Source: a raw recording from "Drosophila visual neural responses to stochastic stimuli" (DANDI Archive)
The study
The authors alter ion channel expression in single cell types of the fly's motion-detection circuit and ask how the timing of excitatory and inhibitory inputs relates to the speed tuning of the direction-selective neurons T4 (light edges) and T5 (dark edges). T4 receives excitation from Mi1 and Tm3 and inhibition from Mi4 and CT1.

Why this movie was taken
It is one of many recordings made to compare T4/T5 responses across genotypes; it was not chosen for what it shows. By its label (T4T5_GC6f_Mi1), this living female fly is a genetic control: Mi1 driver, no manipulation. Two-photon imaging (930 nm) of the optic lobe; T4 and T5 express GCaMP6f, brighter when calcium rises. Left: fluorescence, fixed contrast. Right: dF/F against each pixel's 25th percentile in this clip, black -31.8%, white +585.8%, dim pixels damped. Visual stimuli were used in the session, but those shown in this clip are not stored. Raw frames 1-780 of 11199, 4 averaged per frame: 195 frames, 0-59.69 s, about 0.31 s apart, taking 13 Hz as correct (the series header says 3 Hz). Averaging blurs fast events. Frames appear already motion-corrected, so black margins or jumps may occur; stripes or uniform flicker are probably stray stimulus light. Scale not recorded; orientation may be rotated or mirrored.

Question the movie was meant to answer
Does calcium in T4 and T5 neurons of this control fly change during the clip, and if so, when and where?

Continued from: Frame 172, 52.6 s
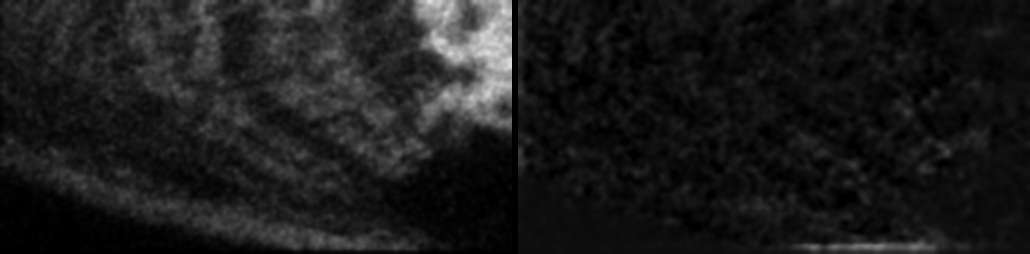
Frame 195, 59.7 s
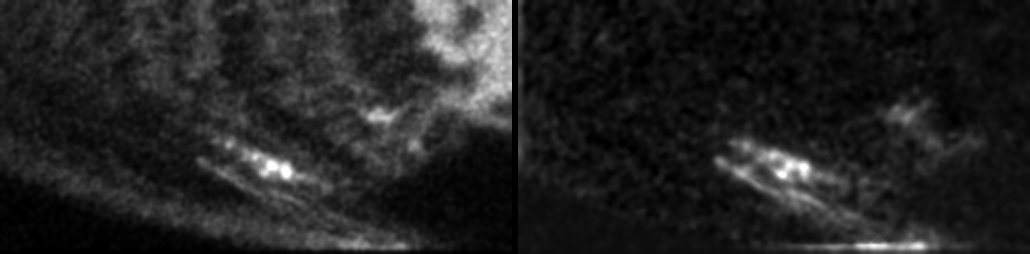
T4/T5 neurons rest until about 56 s, then respond twice, the second time still strongly active as the clip ends. Scattered light rises from 56 s, and by 57.2 s calcium is high in foci along the upper margin, faint in curved neurites near them, and raised broadly along the marginal strip. The pattern closely matches the first response, more so than the fifth, and begins about 48 s after it. By 58.5 s only a small focus and a weak strip signal remain.

After a nearly silent moment at 58.8 s, thin neurites leading from the near end of the strip brighten at 59.1 s, and beads on the central band follow at 59.4 s. By 59.7 s a row of beads is highly active and its centre has moved along the band away from the strip end, as in the second response. A weaker patch across from it near the bright mass shows that two sites, possibly layers, are again driven together. The strip also brightens where the axons meet it, though edge displacement overlaps there.

The repeat of the same two-part sequence suggests that the same light edge is being shown again and that T4 dendrites, axons and terminals are recruited in the same order. Only the start of this wave is recorded, and its decay is not.

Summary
T4 and T5 compare differently timed inputs to detect moving light and dark edges, then send axons to direction-specific lobula plate layers. In this control fly their calcium rested at baseline and rose in brief, local episodes: a weak one at 0.3–0.9 s, then 8.0–10.8 s, 11.1–15 s, 22.2–26.5 s, 32.3–36.3 s, 36.6–38.5 s, 45.5–51.5 s, 56.3–58.8 s, and one from 59.1 s still strong at the end. In the second, third, fourth and sixth main episodes, successive beads lit and faded in place, probably a feature crossing neighbouring receptive fields. The second and third waves ran the same way along the central band; the fourth and sixth ran the opposite way along the strand just inside it. Scattered light in unlabelled tissue suggests that the field brightened during the first, second, fourth, fifth, seventh and eighth episodes and darkened during the third and sixth. The marginal strip responded clearly only with brightening, which fits T4 dendrites in the innermost medulla layer. With darkening it stayed silent and neurites from another side lit up, probably T5 axons. The seventh and eighth episodes repeated the start of the sequence about 48 s later. Calcium usually fell within a second or two, without visible rebound, and stayed low under steady light. The bright mass showed no convincing response; it probably reflects high expression, perhaps in cell bodies.

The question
Yes: T4/T5 calcium changes repeatedly, reaching nearly 600% dF/F or more in single clusters. The movie answers when clearly, to about 0.3 s, and where well: in two adjacent beaded strands, weaker ones toward the bright mass, the upper margin, thin neurites and the marginal strip. Frames at 12.9, 34.5 and 59.7 s show responses; 28.0 s shows rest. Stationary, isolated beads rule out movement as the main cause, but the thin edge streaks are displacement. T4 and T5 are separated only by inference from scattered light and anatomy, since stimulus contrast, direction and speed are not stored.

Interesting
1. Adjacent strands carried waves in opposite directions, whichever way the light changed. They are probably neighbouring lobula plate layers with opposite preferences, perhaps 1 and 2. Fairly sure, as another control fly showed the same reversal and offset at the same times. Test by mapping direction tuning strand by strand.

2. Strip, thin neurites and beads were active in step when the field brightened (12.9, 34.5 s), but the strip was silent when it darkened (24.3, 46.2 s). This suggests T4 dendrites, axons and terminals in one plane, with T5 axons entering from the lobula. Moderately sure; a second control's strip showed a small rise during darkening. Test with T4- or T5-only labelling and logged contrast.

3. The sixth response faded over several seconds, to 51.4 s, while scattered light was falling until about 50 s. A slow dark edge may have kept driving a few columns; tissue shift could contribute. Low confidence. Test with logged stimuli at several speeds and a calcium-independent reference fluorophore.

